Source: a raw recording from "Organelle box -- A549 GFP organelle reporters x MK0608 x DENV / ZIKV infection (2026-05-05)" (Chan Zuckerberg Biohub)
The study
Live human A549 lung adenocarcinoma cells, each well carrying one GFP organelle marker and one mCherry virus reporter, were imaged with or without dengue or Zika virus, in MK-0608 (blocks viral genome replication) or its solvent DMSO.

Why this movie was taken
It is one of 16 fields of well C2, uninfected with DMSO, a vehicle control; well C3 is uninfected with 30 µM MK-0608. Fields may overlap and are not independent replicates. Top left: GFP-TOMM20, mitochondrial outer membrane. Top right: label-free phase, one plane. Bottom left: mCherry pAL40, a DENV infection sensor; from general knowledge, such sensors sit on the endoplasmic reticulum and move into the nucleus when cut by viral protease. Bottom right: merge, GFP green, mCherry magenta. Spinning-disk confocal, 0.353 µm per pixel. Four frames, at 0, 6, 12 and 18 h after the first; cells can move, divide or detach unseen between them. GFP is a maximum projection that may not span the whole cell depth. Fluorescence is shown reduced in size at gamma 0.7 with fixed contrast; the brightest parts can saturate. Bleaching, drift and focus are uncorrected.

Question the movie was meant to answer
Without virus or drug, how do the mitochondria, the sensor's distribution and the cells look over 18 h, and does anything change?

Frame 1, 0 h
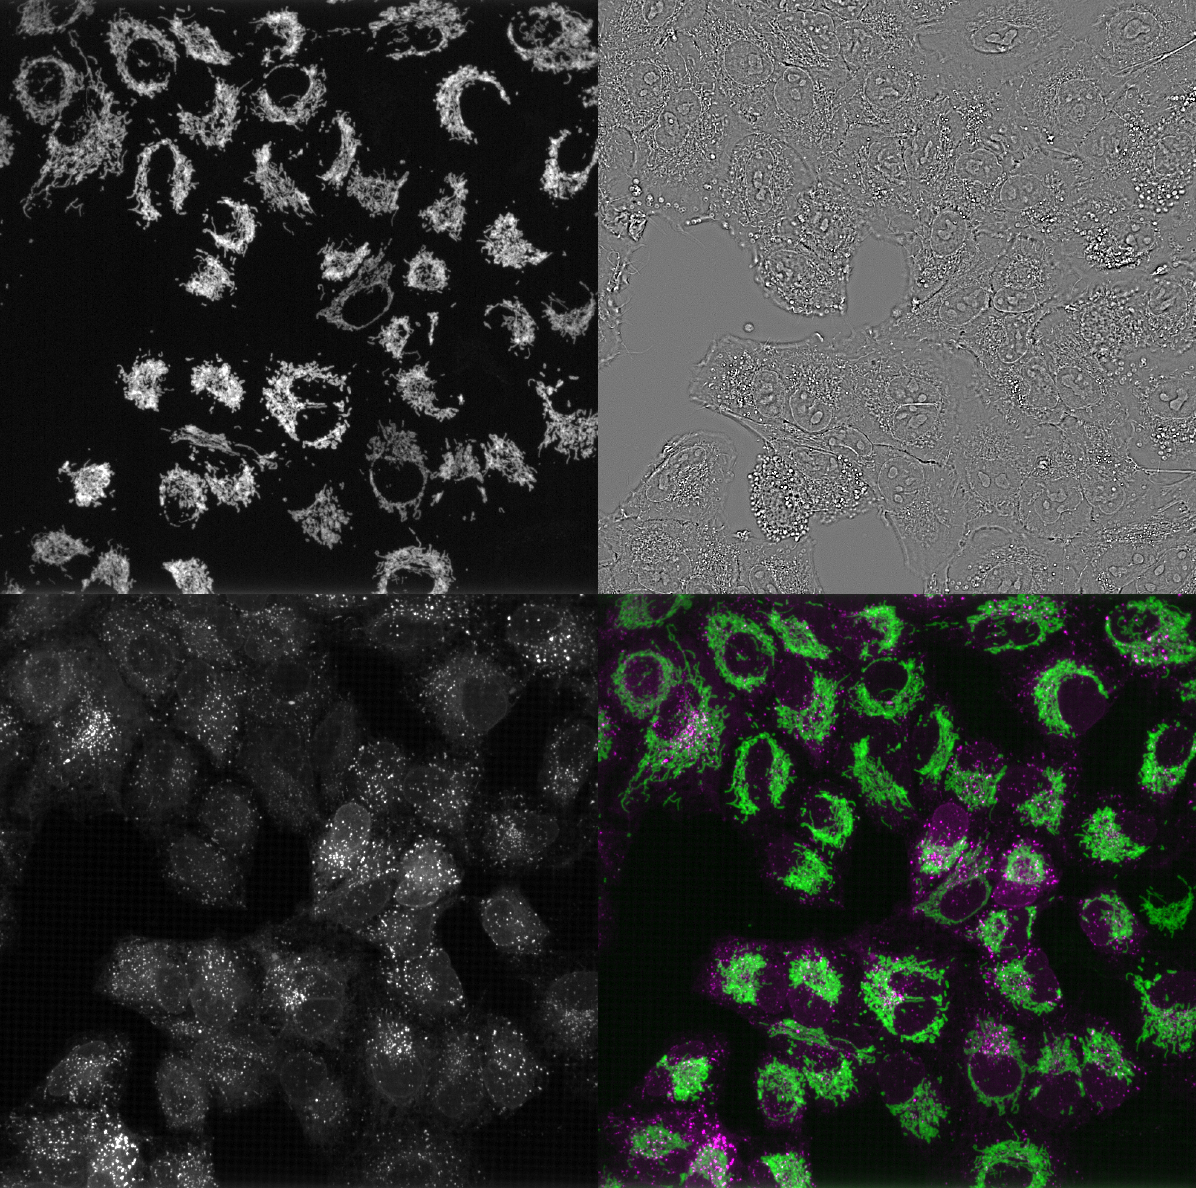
These are A549 cells, a lung adenocarcinoma line that grows as a spreading epithelial sheet. Their mitochondria normally fuse, divide and travel along microtubules, which tends to gather them around the nucleus. The mCherry sensor should stay tethered at the ER unless dengue protease cuts it and frees its reporter to enter the nucleus; with a similar ER-anchored dengue reporter, uninfected cells showed no such move [PMC9640912]. With neither virus nor drug here, this well shows how much mitochondria, sensor and cells change on their own over 18 h.

At the start the cells look healthy: they are flat and attached, with clear nuclei and nucleoli, and they form an incomplete sheet whose thin margins border open gaps. TOMM20 outlines mostly short to medium tubules packed into perinuclear crescents, caps or rings, while a few cells extend long strands outward. TOMM20 level varies between cells. One large cell is probably binucleate: phase shows two nuclear outlines, each with nucleoli, pressed against each other, and a line of mitochondria is wedged into the cleft between them. A failed cytokinesis or a cell fusion before filming could have made it.

The sensor is faint and diffuse with many bright puncta, and its level differs widely between cells. In many cells it also traces the nuclear rim, as an ER-bound protein should. The puncta may be mCherry in lysosomes, where it stays fluorescent [PMC3931630]. A few nuclei carry smooth signal, so some nuclear mCherry may exist without infection. Several cells are full of refractile granules, possibly lipid droplets or lamellar bodies.

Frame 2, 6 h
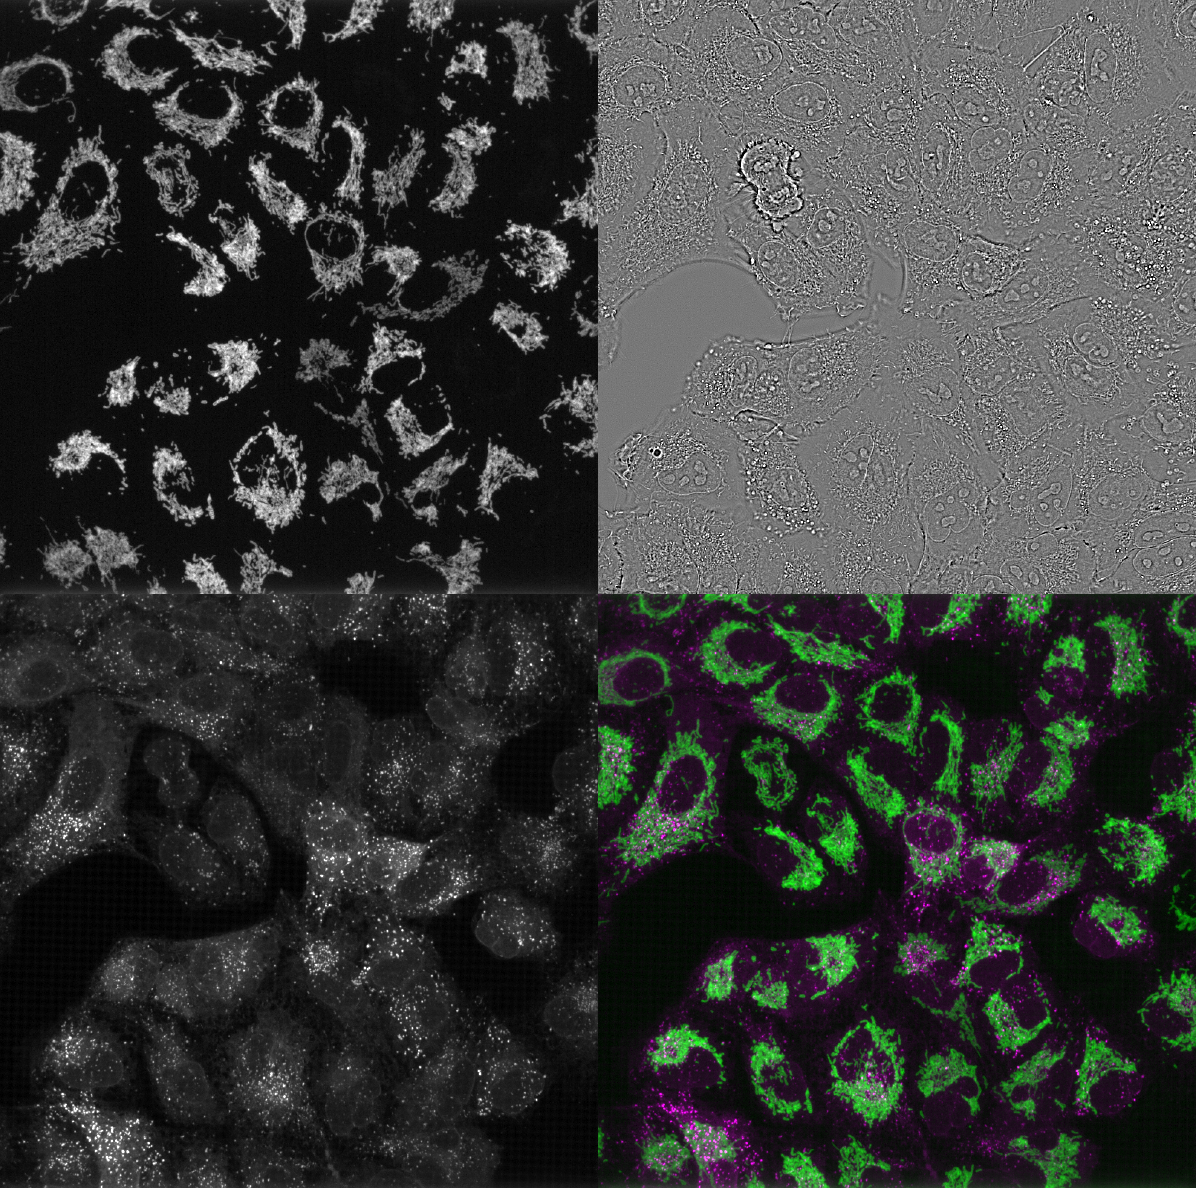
The sheet is still growing and spreading, as expected of unstressed A549 cells. Near the gap, one cell is caught in cytokinesis: phase shows a rounded, refractile body pinched at its waist with a separate chromosome mass in each half, and TOMM20 tubules fill both lobes, so each daughter should inherit mitochondria. Its sensor signal is weak and smooth apart from a few puncta. Because the nuclear envelope opens in mitosis, smooth signal in such a cell should not be read as sensor cleavage.

Neighbouring cells have advanced into the free space. The main gap has shrunk by about a third, from roughly 2,800 to 1,800 µm² within the field, the notch beside it is nearly closed and the lower gap has filled, probably through crawling and flattening, with some help from division.

Mitochondria remain tubular and perinuclear, with reshaped crescents and rings but no general fragmentation or collapse. What is probably the same binucleate cell still has its two nuclei pressed together with a visible line between them; some mitochondria remain along that cleft, while other short tubules lie scattered over the nuclei. Sensor puncta persist with similar cell-to-cell variation, and no widespread nuclear shift appears.

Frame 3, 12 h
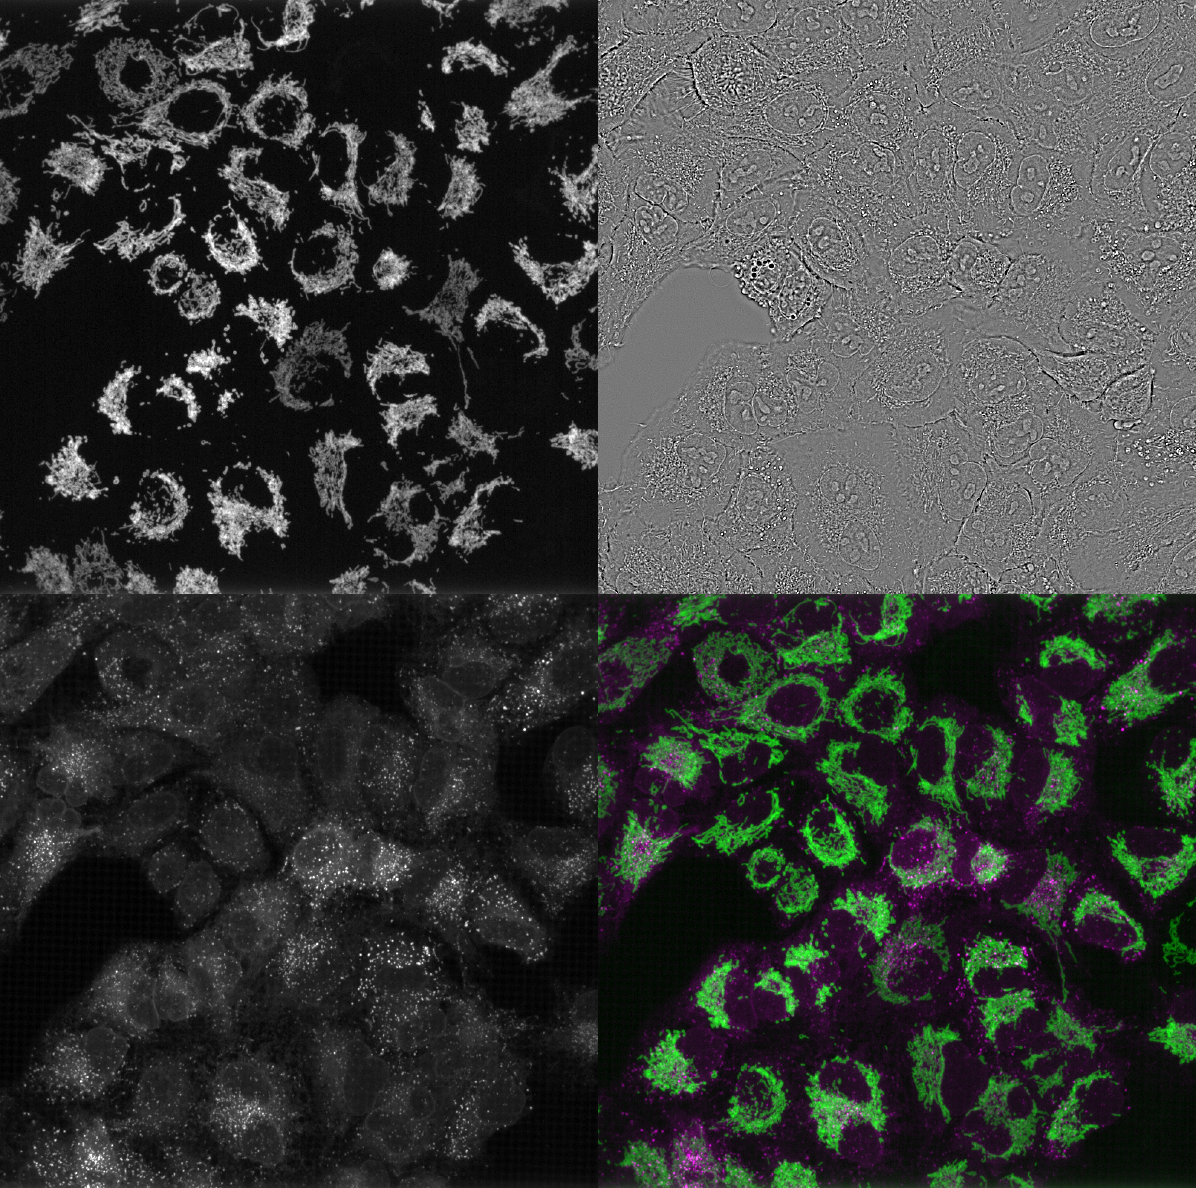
The sheet keeps dividing and rearranging as a healthy control culture should. In the upper sheet one cell has entered mitosis: phase shows condensed chromosomes radiating from a centre, thin retraction fibres tie the rounding cell to its surroundings, tubular TOMM20 encircles the chromosomes and the sensor is excluded from them, which fits prometaphase. The main gap has narrowed only a little, to about 1,600 µm², and the small notch beside it is now closed.

The rounded cell seen in cytokinesis is gone. At the gap margin sits a compact, refractile pair whose TOMM20 forms two small rings side by side, with weak, smooth sensor signal. They are probably sister cells, either from that division after moving or from a later one; six-hour sampling cannot decide. Both contain a mitochondrial network, consistent with inheritance by each daughter. Large, dark vacuole-like bodies have appeared in them, so they are not entirely typical of the sheet.

Elsewhere mitochondria stay tubular. One dim-TOMM20 cell has sent long strands into what is probably a narrow cell extension, where transport along microtubules would carry them. In the large binucleate cell, the two nuclei have moved apart and mitochondria and sensor puncta now crowd the space between them, near where the centrosomes may lie.

Sensor puncta have dimmed while staying about as numerous. Turnover, bleaching or focus could contribute, but the diffuse sensor has not dimmed with them. Nuclei show no general brightening, so nothing suggests sensor cleavage.

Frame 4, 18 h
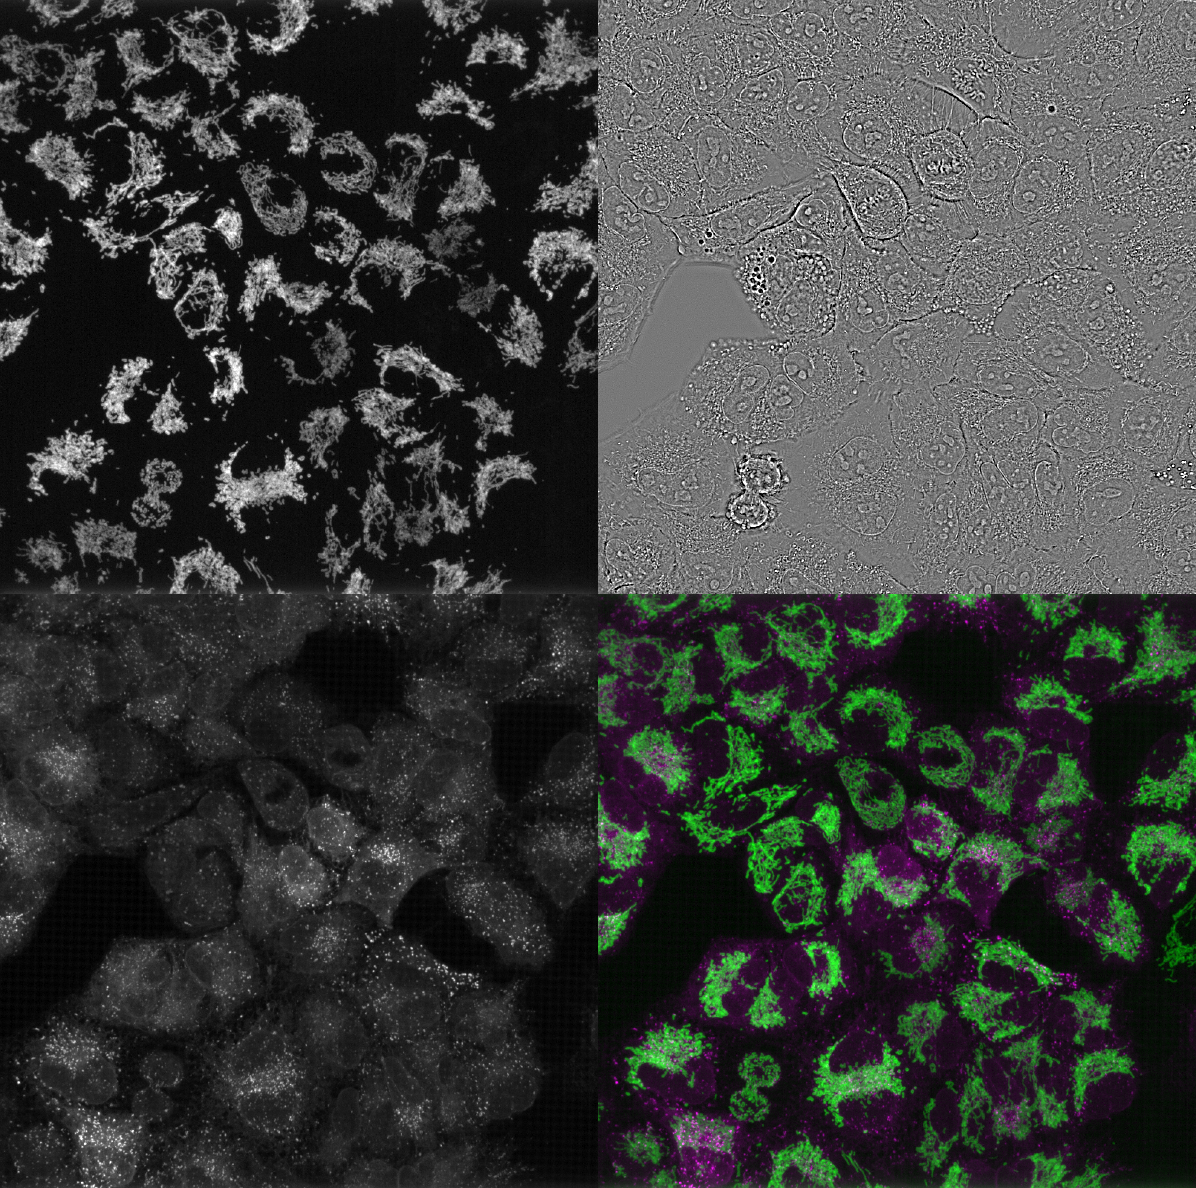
The culture is still proliferating, with four cells probably caught in division. Low in the sheet, a refractile pair is in late cytokinesis or just past it: two small TOMM20 rings touch, and their mitochondria are shorter and more dotted than their neighbours'. Near the centre, two rounding cells show condensed chromosomes drawn into a bar, with the sensor excluded from them and tubular mitochondria around them, suggesting late prometaphase or metaphase. Above them a fourth cell also has condensed chromosomes but almost no TOMM20 or sensor signal, so a cell that lacks both reporters divides too. In other cells, mitotic fission breaks up the network most strongly by metaphase and tubules re-form during cytokinesis [PMC8595210]; the order seen across these different cells does not match that simply.

The earlier pair beside the gap has probably spread and reopened its networks, supporting the sister-cell reading, but that site is still crowded with vacuole-like bodies and refractile granules. The dim-TOMM20 cell's long strand is gone; two dim clusters nearby may be its daughters. In the binucleate cell, mitochondria and sensor puncta now form a band between the two nuclei. Bordering cells have narrowed the gap further, to about 1,250 µm².

Sensor puncta persist but are dimmer again, and a few nuclei carry smooth signal, a background that infected wells must exceed. Over 18 h, cells move and divide, but mitochondria show no general collapse and the sensor no widespread nuclear shift.

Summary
A549 cells grow as a crawling, dividing epithelial sheet, with mitochondria gathered around the nucleus, probably along microtubules. The mCherry sensor should stay outside the nucleus until viral protease cuts it. At 0 h, cells were flat and attached around open gaps; TOMM20 marked tubular crescents and rings, and sensor puncta varied widely between cells. By 6 h the bordering cells had advanced, the lower gap had filled and one cell was in cytokinesis, with mitochondria in both lobes. By 12 h the small notch had closed, a compact, probable sister pair sat beside the remaining gap and another cell was in prometaphase. One large cell is probably binucleate throughout: its nuclei were pressed together at 0 and 6 h, then separated by 12 h with mitochondria packed between them. At 18 h the pair had probably spread, another pair was finishing division and three cells had condensed chromosomes. Cell-free space in the field fell from about 3,900 to 1,250 µm². Tubular networks persisted in most cells throughout.

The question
Partly answered. Without virus or drug, mitochondria stay mainly tubular and perinuclear in all four frames, though individual networks are reshaped. The sensor remains diffuse with puncta; a few nuclei carry smooth signal, but in about twenty sampled nuclei per frame it was typically 0.75 to 0.92 of the surrounding level, with no rise over time. Something does change: punctum number stays similar but the brighter puncta dim by about 44% over 18 h. Another field of this well and one field of the MK-0608 well dim similarly, so it is not particular to this field. Diffuse sensor does not fall, so simple bleaching is not a full explanation; turnover or focus may add to it. The cells spread (0 to 18 h) and divide (6, 12 and 18 h), with no obvious widespread death, although the cells beside the gap became vacuolated. Six-hour gaps prevent secure tracking and could hide brief events. One field gives no measure of well-to-well variation, and DMSO effects cannot be separated without a solvent-free well.

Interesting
Some cells seem to lack both reporters: from 6 to 18 h, phase shows cells in the upper sheet where TOMM20 and sensor are nearly absent, and one such cell is in mitosis at 18 h, so they are alive and dividing. They may have silenced or lost the constructs and could hide infection in sister wells. Fairly confident; test by staining endogenous TOMM20 and mCherry, plus viral antigen in infected wells.

Some uninfected nuclei carry smooth mCherry (for example at 0, 6 and 18 h). This could be free reporter from non-viral cleavage, high expression, or out-of-focus cytoplasm above the nucleus; untargeted mCherry does enter HeLa nuclei [PMC13399571]. Signal fairly clear, cause uncertain; test with confocal stacks, mCherry blots and a cleavage-resistant sensor.

Mitochondria differ between dividing cells: tubules remain in the 6 h cytokinesis and in the early mitotic cells at 12 and 18 h, but the late pair at 18 h is more dotted. Fission is expected to peak by metaphase and reverse by cytokinesis [PMC8595210], so this order is unexpected. Another field of this well has early mitotic cells with short, dotted mitochondria, so fission may vary between cells, though rounding can distort projections. Low confidence; image every few minutes with a chromatin marker, with and without DRP1 knockdown.

